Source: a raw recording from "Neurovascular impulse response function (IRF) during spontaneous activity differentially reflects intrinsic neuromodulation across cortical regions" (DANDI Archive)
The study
The authors use widefield imaging of dorsal cortex in awake, head-fixed mice to compare spontaneous neuronal calcium, haemoglobin and release of norepinephrine or acetylcholine, with pupil, whisking and body movement as arousal measures.

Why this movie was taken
It is one of many resting-state recordings, not chosen for what it shows, and may be uneventful. Female Thy1-jRGECO1a mouse with EEG electrodes, no stimulus; windows over both hemispheres, anterior up (the picture may be rotated or mirrored). Left: population neuronal calcium (jRGECO1a). Middle: norepinephrine (GRAB-NE). Right: total haemoglobin (blood volume; dilating vessels brighten). All panels show the same field; single cells are not resolved. Grey is each pixel's clip median; brighter is more, darker is less. The clip is 54 s of a 10 Hz recording, 181 frames 0.3 s apart; in the middle and right panels every other frame is interpolated. Fluorescence was corrected for haemoglobin absorption, but vessel artefacts can remain; motion and bleaching were not corrected. Images are smoothed and masked; contrast is specific to this movie. Scale not recorded. Pupil diameter goes from about 41% to 27% of eye diameter (recording median 50); whisking and body movement stay near their medians.

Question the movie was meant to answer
How do spontaneous neuronal calcium, norepinephrine and blood volume vary over time and across cortex, and does the coupling between calcium and blood volume depend on neuromodulation?

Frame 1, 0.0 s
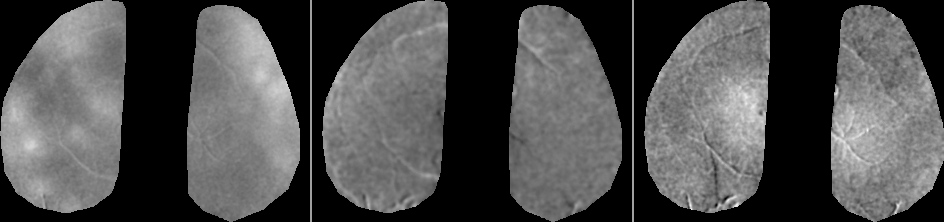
The cortex of an awake mouse at rest is running on its own internally generated activity. Thy1-positive excitatory neurons, mainly pyramidal cells, carry jRGECO1a, so the calcium signal reports summed population activity in their cell bodies, dendrites and axons. Locus coeruleus axons release norepinephrine across the cortex, which GRAB-NE senses. Active neurons and their partner interneurons and astrocytes normally relax arteriole muscle, raising blood volume about a second later, whereas norepinephrine can constrict the same vessels. The experiment asks whether this coupling shifts with neuromodulation as arousal drifts.

At this moment, neuronal activity is patchy: calcium is raised in several lateral and posterior patches of one hemisphere and along the anterolateral cortex of the other. Norepinephrine sits close to its clip median nearly everywhere; its thin lines follow vessels and are probably residual blood or motion artefact. Blood volume is high in medial, mid-to-posterior cortex of both hemispheres, where a branching surface vessel stands out in the close-up, suggesting it is dilated or slightly displaced. Calcium there is not comparably high, so this blood may trail activity from before the clip, or reflect arousal-related vascular control; one frame cannot decide.

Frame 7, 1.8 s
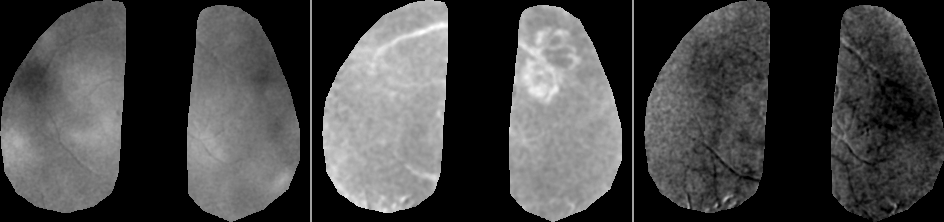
Norepinephrine is rising across the cortex while blood volume drains from it. GRAB-NE climbs by about 2.5% in both hemispheres, and total haemoglobin falls over the same 1.8 s, most deeply in lateral cortex of one hemisphere. Fine surface branches there darken progressively, as expected if arterioles are narrowing. Norepinephrine may be driving this constriction, but the two changes begin almost together, so the fall may also be the end of an earlier dilation. Incomplete haemoglobin correction could add to GRAB-NE as blood leaves, most clearly along vessels. The loops in anterior cortex of one hemisphere have no counterpart in blood volume or calcium and rise with their surroundings, only more strongly, so they are probably patches of uneven sensor expression rather than vessels or local release.

Neuronal activity runs on a faster clock. Calcium rises anteriorly, dips, then surges near 1.2 s in lateral and anterolateral cortex of both hemispheres, probably through synchronised network input, and largely subsides by 1.8 s. Blood volume has not followed this surge cortex-wide, though its response may still be due. The main vessel's abrupt brightness changes favour slight displacement over dilation in the earlier note.

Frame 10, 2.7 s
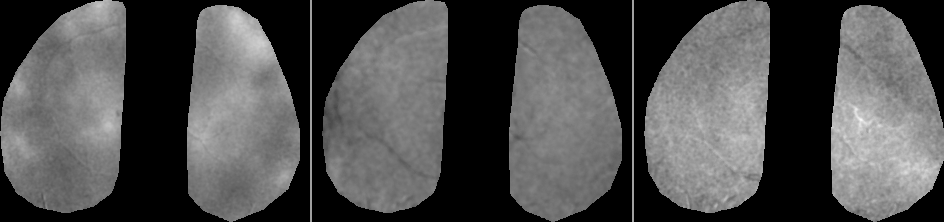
Blood is refilling the cortex while the norepinephrine signal falls, reversing the previous trend. Total haemoglobin rises in both hemispheres, most strongly in mid-to-posterior cortex of one, where a branching surface vessel brightens progressively from 2.4 s. This is probably a dilating arteriole, as the whole branch brightens without the paired dark and bright edges of displacement. The delay of about a second after the calcium surge near 1.2 s fits neurovascular coupling, but the match in space is partial: lateral to anterior cortex of that hemisphere surged yet lags in refilling.

GRAB-NE drops by about 2% within 0.9 s almost everywhere, and its anterior loops fade with it. Two explanations remain: norepinephrine is cleared and lets arterioles relax, or returning blood absorbs some fluorescence. Vessels darkening in GRAB-NE point to some absorption along them. Yet a mouse carrying a sensor that cannot respond to norepinephrine showed larger blood swings with almost no opposing signal in the tissue between vessels, so the near mirror-image of blood volume probably contains a real fall in norepinephrine.

Neuronal activity dips at 2.1 s, then recovers, strongest anteriorly in one hemisphere by 2.7 s, too recent to explain this refilling.

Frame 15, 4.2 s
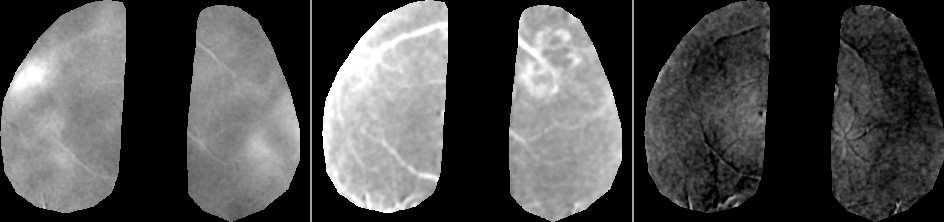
The cortex loses blood volume quickly and widely while GRAB-NE rises. Refilling peaks near 3.0 s, when surface branches in mid-cortex of one hemisphere are fullest. Lateral cortex of the other hemisphere then fades first, and after 3.6 s total haemoglobin falls steeply in both, with medial cortex holding its blood longest. Branches converging near the midline end darker than the surrounding tissue, consistent with narrowing vessels. Such speed could also involve a pressure change or aliased heartbeat.

GRAB-NE begins rising between 3.0 and 3.6 s, in the same step as blood begins to leave, and climbs across both hemispheres by 4.2 s. By 3.6 s it has made about a third of its rise while blood has made little more than a fifth of its fall, so a norepinephrine pulse driving constriction is plausible, although the lead is too small to prove it. Vessels brighten in GRAB-NE and calcium alike, so some residual absorption or movement probably remains along them.

Neuronal activity does not fall in parallel. Calcium patches fade and shift, then anterolateral cortex of one hemisphere surges at 4.2 s. The anterior activity seen at 2.7 s is followed by blood loss, so a cortex-wide drive is overriding local activity here.

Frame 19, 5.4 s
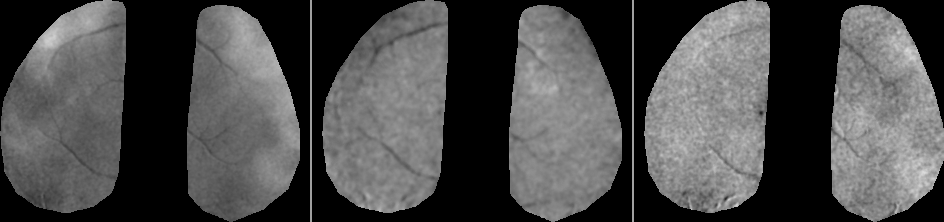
Blood drains from the cortex until about 4.8 s, then refills both hemispheres within roughly 0.6 s. Lateral cortex of one hemisphere empties deepest yet refills strongly, and the branches converging near the midline fade back toward their surroundings. This is the second trough about 3 s after the first, faster than the roughly 0.1 Hz vasomotion typical of mouse cortex. The steep, shared swing suggests a cortex-wide drive rather than arterioles responding to their local neurons. Norepinephrine, released widely by locus coeruleus axons, is one candidate; breathing-linked pressure and aliased heartbeat are others.

Neuronal activity moves anteriorly at 4.5 s, subsides, then rises again anterolaterally in both hemispheres by 5.4 s. The earlier of these surges could contribute to refilling, but blood also returns where calcium was low.

GRAB-NE peaks near 4.8 s, its highest level so far, then collapses as blood returns, with vessels flipping from bright to dark and the anterior loops nearly gone. The vessel reversal probably reflects residual absorption or movement, but the tissue between vessels swings too, as a brief norepinephrine pulse relaxing its grip on arterioles would predict. The same vessel flip in calcium makes its overall dimming suspect, though not its moving patches.

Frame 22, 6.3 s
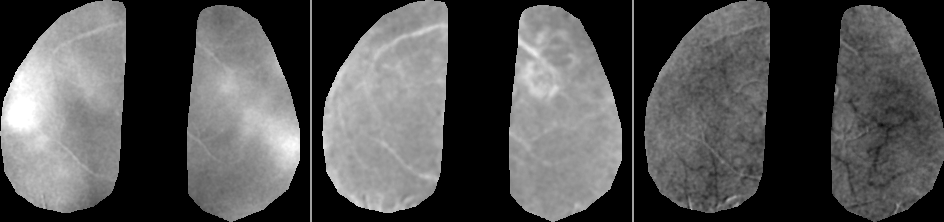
Neuronal activity sweeps along lateral cortex of both hemispheres. Calcium surges anteriorly and anterolaterally at 5.7 s; its focus then appears progressively more posterior, ending in a strong mid-lateral patch on one side and an oblique, posterolaterally directed band on the other. This probably reflects a spontaneous travelling wave coordinated between hemispheres, perhaps involving somatosensory cortex, though areas activated in sequence would look similar.

Meanwhile blood drains from both hemispheres, most steeply after 6.0 s, and a branching network in lateral cortex of one hemisphere darkens as if its arterioles narrow. The last filling has lasted less than a second, and blood is still falling, so the next trough has yet to come. Anterior cortex keeps slightly more blood, possibly from its earlier activity; the newest lateral surge is too recent to judge.

GRAB-NE rises again as blood leaves, for the third time, which fits recurring norepinephrine pulses that constrict arterioles but does not show which change comes first. The large vessels flip from dark to bright in all three signals, which residual absorption alone does not explain; displacement or overcorrection probably contributes there.

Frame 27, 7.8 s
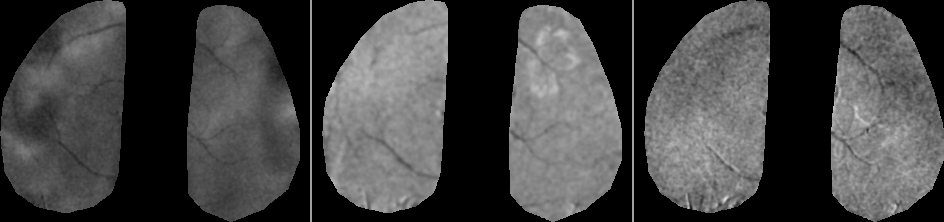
Neuronal activity passes through lateral cortex and leaves a quiet zone behind it. The strong mid-lateral calcium patch moves posteromedially through 6.9 s. Lateral cortex of both hemispheres then falls below its surroundings by 7.2 s, and by 7.8 s the depression on one side lies farther posteriorly with new activity anterior to it. This is probably reduced firing trailing a slow travelling wave, as in low-arousal cortical up and down states. The depression starts before blood returns, so it is not simply absorption, although the cortex-wide dimming at 7.5 s could be.

Blood drains until about 7.2 s, then refills both hemispheres, most strongly mid-to-posteriorly, while anterior cortex lags. The roughly one-second delay after the lateral surge fits neurovascular coupling, but the spread is broader than that surge. Troughs near 1.8, 4.8 and 7.2 s now suggest a rough 2.5-3 s rhythm.

GRAB-NE peaks with the trough and collapses during refilling, as it did in the previous two swings. A shared norepinephrine drive that repeatedly narrows and releases arterioles would explain both the breadth and the opposition, though some absorption along vessels remains possible.

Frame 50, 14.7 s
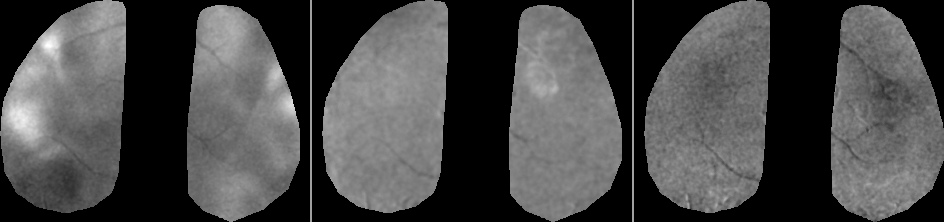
The cortex keeps cycling between active and quiet states, with activity often shifting from front to back. Calcium surges in anteromedial cortex of one hemisphere at 9.0 s, and by 10.2 s mid-to-posterior cortex is active on both sides while anterior cortex has fallen quiet. Lateral cortex of both hemispheres then fires in a strong matched surge at 10.8 s. Another cycle follows: bilateral anterolateral activity from 12.3 s, strongest at 12.9 s, gives way to local depression and posterior activity by 13.5 s, then lateral cortex surges again at 14.7 s. This supports slow, low-arousal waves, although sequential activation remains possible.

Blood is low near 9.6-10.2 s, fills by 12.0 s and falls again to 13.8 s. A mid-lateral branching network brightens about 1.2 s after the 10.8 s surge and close to it, the best match to neurovascular coupling so far. The 9.0 s anteromedial surge falls during cortex-wide blood loss; its own territory still gains blood relative to the rest by 10.2 s, so a local response is probably hidden under the shared fall.

GRAB-NE peaks near 9.6, 11.4 and 13.2 s, each lower than the earlier peaks. It stays modest at 10.2 and 14.7 s despite low blood, so the earlier mirror-image account is incomplete.

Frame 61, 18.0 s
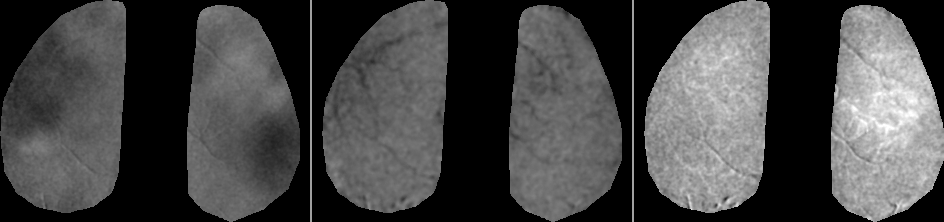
Large waves of population activity, each followed by quiet cortex, continue, but they no longer run only front to back. After the lateral surge subsides, calcium rises anterolaterally and posteriorly by 15.9 s. A much stronger surge fills mid-lateral cortex of one hemisphere at 16.8 s, with a posterolateral partner opposite that spreads along its whole lateral cortex at 17.1 s. By 17.4 s activity lies anteriorly on the first side and in an oblique band on the other, and by 18.0 s lateral cortex is depressed on both. This partly corrects the earlier front-to-back description; reduced firing after synchronous activity is probable.

Blood refills by 15.9 s, dips posteriorly around 16.8 s, then rises widely by 18.0 s. The fullest branching network lies in the hemisphere whose lateral cortex surged at 17.1 s, about 0.9 s earlier, as neurovascular coupling predicts. The equally intense 16.8 s patch opposite gains far less, so local calcium amplitude alone does not predict filling.

GRAB-NE falls by nearly 2% between 15.0 and 16.8 s although blood volume ends almost where it started, then stays low. Residual absorption cannot explain that, so norepinephrine release is probably waning, while darkened vessels may still carry some absorption.

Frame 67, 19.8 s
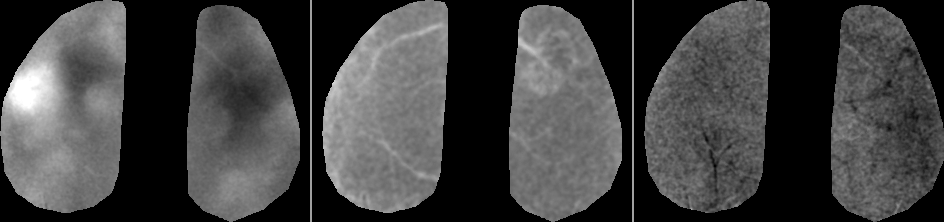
Arterioles in both hemispheres are probably constricting after the last filling. Total haemoglobin falls slowly from 18.0 s and steeply after 18.9 s, and the mid-lateral network that was fullest now darkens along many of the same branches. Fading in place supports calibre change over displacement. In that hemisphere, posterolateral cortex loses blood first, about a second after its calcium depression at 18.0 s, so reduced neuronal drive may contribute. A posterior vascular tree opposite also darkens from 18.9 s, and the breadth of the loss still suggests a shared drive.

Neuronal activity reaches a widespread low at 18.3 s, then returns in brief anterolateral and posterior patches. By 19.8 s lateral cortex of one hemisphere surges strongly while central cortex of the other is depressed, so the hemispheres are not always coordinated. Blood has not yet had time to respond.

GRAB-NE bottoms near 18.6 s, after blood began falling, then climbs by about 2% as the steep loss develops. The offset argues against a perfect mirror. Rising norepinephrine could therefore be deepening a constriction that reduced neuronal drive had already begun.

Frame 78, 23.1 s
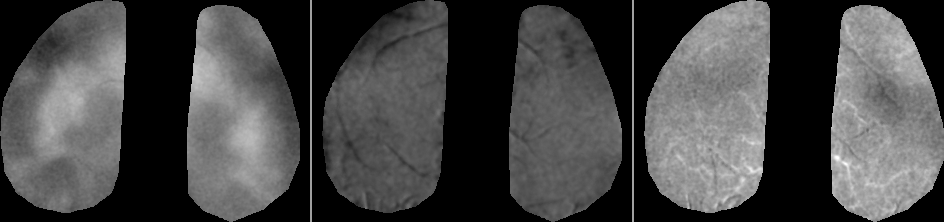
Blood volume reaches another trough at 20.4 s, then returns in two stages: partly, from the back, by 21.0 s, and widely by 23.1 s, when posterior and medial branches brighten in place, probably as arterioles dilate. The later filling follows posterolateral calcium surges in both hemispheres at 21.6-22.2 s, which fits neurovascular coupling, though it spreads beyond them. Anterior-to-central cortex refills last, roughly where calcium was depressed at 19.8-20.4 s, so reduced neuronal drive may withhold dilation there. The intense lateral surge at 19.8 s brings no absolute filling, but by 20.4 s its territory has lost less blood than the rest of the cortex, so a local response probably offsets part of the shared fall.

That surging cortex falls into deep depression by 20.4 s, consistent with a down state after synchronous firing. Activity then flanks it anteriorly and posteriorly, reappears anterolaterally at 22.2-22.5 s, and forms matching oblique mid-lateral bands by 23.1 s as anterior cortex quiets. The hemispheres have thus regained coordination.

GRAB-NE peaks at the blood trough and falls furthest during the late filling. Declining norepinephrine may be releasing arterioles from constriction, although darkened vessels show that some absorption remains.

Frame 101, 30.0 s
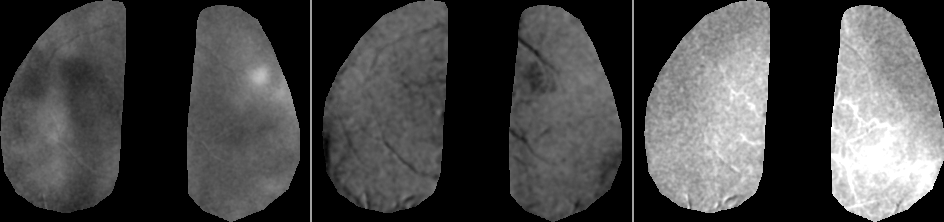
Neurons across central and lateral cortex fire together in one of the strongest surges so far, and local blood volume follows it well. After a bilateral mid-lateral surge at 23.7 s, whose territory fills in one hemisphere by 24.6 s, calcium fills mid-cortex of both hemispheres at 25.5 s, most intensely in one, while anterolateral cortex stays depressed. By 26.1 s anterior and central cortex of both hemispheres is nearly silent, probably a widespread down state. Blood then fills a mid-lateral branching network in the strongly activated hemisphere but stays low in posterior cortex opposite, where calcium had been depressed. This is a better spatial match to neurovascular coupling than the earlier one.

After a shallow trough near 28.2 s, arterioles probably dilate again: by 30.0 s blood reaches its fullest level yet, greatest posteriorly in the same hemisphere. Posterior cortex there stayed active from 27.9 to 29.1 s, ending in a surge about 0.9 s before the peak, so local activity probably shapes this filling, though blood rises opposite too.

GRAB-NE falls between 27.6 and 28.2 s, before the filling, then stays level while blood rises by about 1.4 µM. Residual absorption would have kept dimming it; a norepinephrine decline that lets vessels relax fits better.

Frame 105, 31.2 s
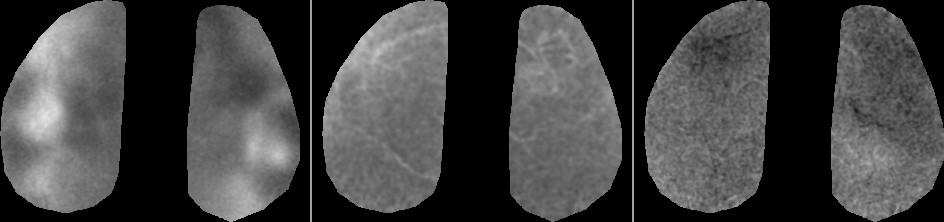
Arterioles across both hemispheres probably constrict, emptying the largest filling so far within 1.2 s. Total haemoglobin falls first where it was highest, in posterior cortex of one hemisphere. The more anterior branch network there fades and then turns dark by 31.2 s, while two posteromedial branches stay bright until 30.9 s. This staggered loss along fixed branches favours regional calibre change over displacement, although its speed and breadth still suggest a shared drive.

Neuronal activity alternates between hemispheres. A strong lateral calcium surge at 30.3 s coincides with deep central depression opposite. By 31.2 s lateral cortex surges again on the first side, with a posterolateral partner opposite. The depression deepens while blood is already leaving, so absorption alone cannot explain it; a down state is likelier. It also comes too late to have started the drainage.

GRAB-NE rises by more than 1%, first anterolaterally in one hemisphere, near where blood then falls lowest. Renewed norepinephrine release that constricts arterioles would explain why the loss is so broad, although pressure changes and some absorption along the brightening vessels remain possible.

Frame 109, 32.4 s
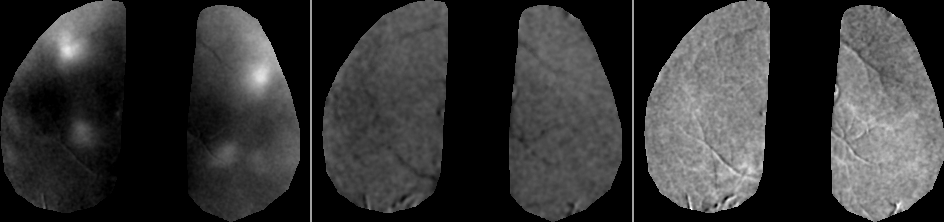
Neurons across most of both hemispheres fall nearly silent together, the deepest and widest depression so far, probably a synchronised down state. The lateral calcium surge gives way to strong posterior activity on one side and posterolateral activity on the other at 31.8 s; within 0.3 s mid-cortex goes dark, and posterior cortex follows by 32.4 s. Small patches then fire anterolaterally and more posteriorly in both hemispheres, at roughly matching sites, perhaps restarting activity through callosal or shared thalamic input.

Blood refills broadly, mostly after 31.8 s, about a second after the surges. That delay fits neurovascular coupling, but filling extends well beyond them, and anterior cortex of one hemisphere lags. Paired bright and dark vessel edges at 32.4 s indicate brain displacement, so arteriole calibre there is uncertain.

GRAB-NE falls by well over 1% as blood returns. Declining norepinephrine could be relaxing arterioles across the whole cortex, which would account for filling beyond the active sites, although the order of the two changes is unresolved. Residual absorption may deepen the calcium dimming, but the sharply bounded depression at 32.1 s has no matching blood pattern.

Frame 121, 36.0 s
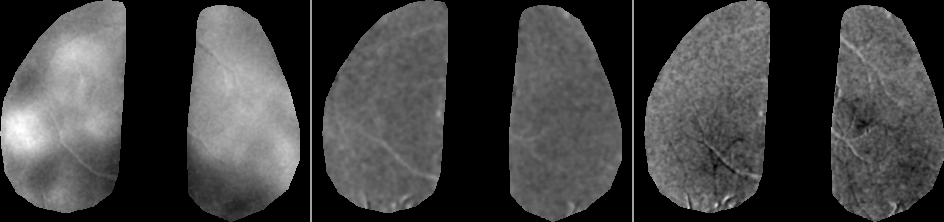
Central cortex recovers from its down state and exchanges roles with its surroundings. The anterolateral patches persist at 33.0 s around a deep bilateral depression. By 33.6-34.2 s calcium rises across central and medial cortex of both hemispheres while the anterolateral margins dim, probably as recently active neurons fall quiet. Activity wanes at 34.8 s, forms roughly mirrored oblique bands at 35.4 s, then surges posterolaterally in one hemisphere by 36.0 s as posterior cortex opposite is depressed.

Blood follows part of this sequence. At 33.6 s it drains centrally about a second after that region fell silent, but remains anterolaterally in one hemisphere where neurons had stayed active. This is a good bilateral match to neurovascular coupling. The broad filling at 34.8 s could follow the central activity, whereas mid-to-posterior branches darken again by 36.0 s. That trough comes only about 1.8 s after the cortex-wide low at 34.2 s, so the swings are not strictly periodic.

GRAB-NE barely changes while blood gains about 1.2 µM at 34.8 s, far less than in earlier swings. A fixed absorption error would not vary like this, so this filling probably owes more to neurons than to falling norepinephrine.

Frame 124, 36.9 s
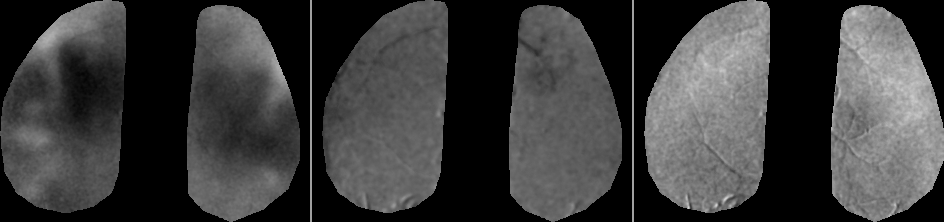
Central cortex fires strongly, then falls quiet, probably as a down state after synchronous activity. The posterolateral calcium surge wanes by 36.3 s as anterior-to-central cortex of the same hemisphere surges and an oblique mid-lateral band forms opposite. Calcium drops widely at 36.6 s. By 36.9 s a deep, bounded depression occupies much of the cortex that had just fired, while the anterolateral margins of both hemispheres become active again, as they did around the 32.4 s down state. Residual absorption may deepen the abrupt dimming, but blood volume shows no such boundary.

Blood refills from front to back within 0.9 s. Anterior filling accompanies the 36.3 s surge, so that surge is too late to have started it; earlier activity may contribute. Posterior cortex, depressed at 36.0 s, fills last, as weaker neuronal drive would predict, although branches near the midline of one hemisphere also lag.

GRAB-NE falls only after 36.6 s, when blood is already well on its way back. A norepinephrine decline cannot therefore have started this refilling, though it may prolong it.

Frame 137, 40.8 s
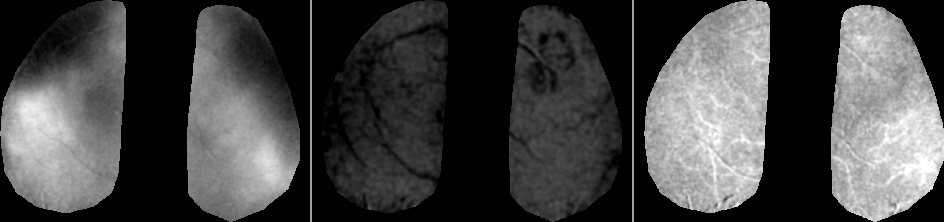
Neuronal activity travels from front to back along the lateral margins of both hemispheres, with quiet cortex taking its place. After depression spreads posteriorly at 37.5 s, calcium is high anterolaterally at 38.1 s, farther back along both lateral margins by 39.0-39.6 s, and intense mid-to-posterolaterally at 39.9-40.2 s. Anterolateral cortex then falls into deep, bilateral depression, probably a down state after its own activity. A travelling wave fits best, although the separate central patch at 40.2 s suggests several sites are recruited.

Blood follows this pattern well: posterolateral cortex of one hemisphere empties at 39.0 s, about a second after its neurons fell quiet, while anterior cortex stays fuller. By 40.8 s fine branches brighten across both hemispheres, strongly posterolaterally in one, probably as arterioles dilate about a second after the surge. Filling of anterior cortex, now silent, suggests a shared drive too.

GRAB-NE holds level through a shallow dip in blood at 39.6 s, then plunges by about 2% during filling, roughly twice as much per unit of blood as in most earlier swings. That disproportion suggests that norepinephrine is really falling and helping arterioles dilate, although sharply darkened vessels show some absorption as well.

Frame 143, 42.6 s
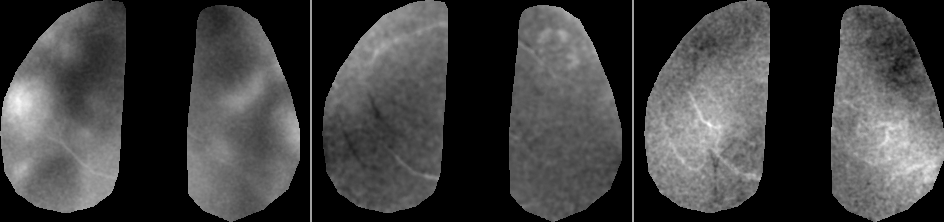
Blood volume now separates by region much as recent neuronal activity did. Total haemoglobin peaks near 41.4 s, then anterolateral cortex of both hemispheres empties first, about a second after its deep calcium depression. Mid-to-posterolateral networks stay fuller, following the 40.2-41.4 s surges. This fits neurovascular coupling, with arterioles probably losing their dilating drive where neurons fell quiet; the anterior filling at 40.8 s may therefore partly have been a delayed response to earlier activity, not only a shared drive.

Neuronal depression spreads backward along one lateral margin by 41.1 s while activity shifts medially, surging centrally at 41.4 s with a posterolateral partner opposite. Posterolateral cortex fires again at 42.3 s, and its focus moves forward by 42.6 s as central-to-medial cortex is depressed. Waves probably can travel back to front too.

GRAB-NE rises by more than 2% after 41.4 s, most anteriorly where blood leaves, while vessels in still-filled lateral cortex stay dark. A returning norepinephrine pulse probably helps drain the cortex as a whole, but the regional opposition is not what uniform release would give, so residual absorption or uneven release adds to it.

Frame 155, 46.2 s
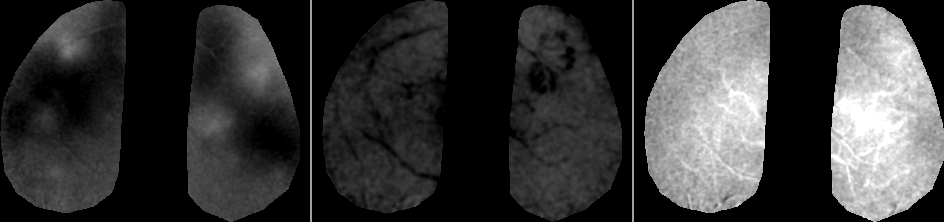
Neurons in both hemispheres fire in matched bursts, then fall largely quiet together. Calcium surges laterally on both sides at 43.8 s, and by 44.4 s the same cortex is depressed, probably in a down state. Activity moves to central and posterior cortex at 45.0 s and to medial patches at 45.6 s, before a deep depression spreads at 46.2 s, sparing anterior patches on both sides and a medial patch in one hemisphere.

Blood is partly filled at 43.8 s, wanes, then rises steeply after 45.6 s to one of its fullest levels. Lateral cortex gains blood relative to the rest within 0.6 s of its surge, a modest local response masked by the cortex-wide waning. Medial branches of one hemisphere brighten first in the later rise, about 0.6 s after the 45.0 s surge there, also suggesting neurovascular dilation. Filling then spreads far wider, so a shared drive probably contributes. Paired vessel edges at 45.0 s indicate displacement.

GRAB-NE dips with the partial filling at 43.8 s and plunges by about 2% with the final one, as vessels and anterior loops darken. Falling norepinephrine is a plausible shared drive for that broad dilation. Residual absorption may add to it and deepen the calcium dimming, but not create its bounded pattern.

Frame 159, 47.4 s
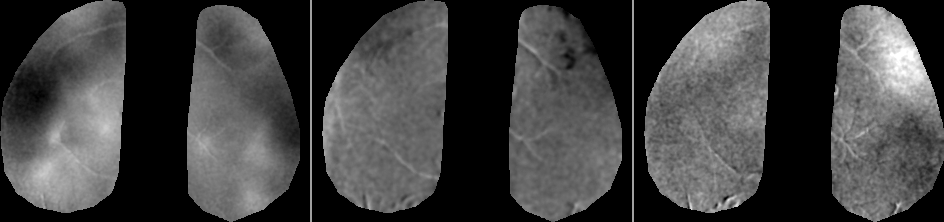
Local neuronal activity now seems to shape where blood stays as the large filling empties. Anterolateral cortex of both hemispheres fires intensely at 46.5 s, falls back within 0.3 s, then fires again more weakly at 47.1 s, probably as paired bursts through callosal or shared thalamic input. By 47.4 s lateral cortex is depressed on both sides while mid-to-posterior activity rises.

Blood drains from both hemispheres, and in one the medial network fades along its branches, probably as arterioles constrict. Mid-lateral cortex there, silent at 46.2 s, empties deepest about a second later, whereas its anterolateral cortex stays full and brightens after the 46.5 s surge. The matching site opposite also keeps more blood than its surroundings, though less. This is strong spatial evidence for neurovascular coupling.

GRAB-NE climbs by more than 2% as blood leaves, which fits renewed norepinephrine release constricting most of the cortex. It stays low, with dark loops, near the still-filled anterolateral cortex of one hemisphere; residual absorption or locally weaker release could explain that exception, and absorption may also inflate the late calcium rise.

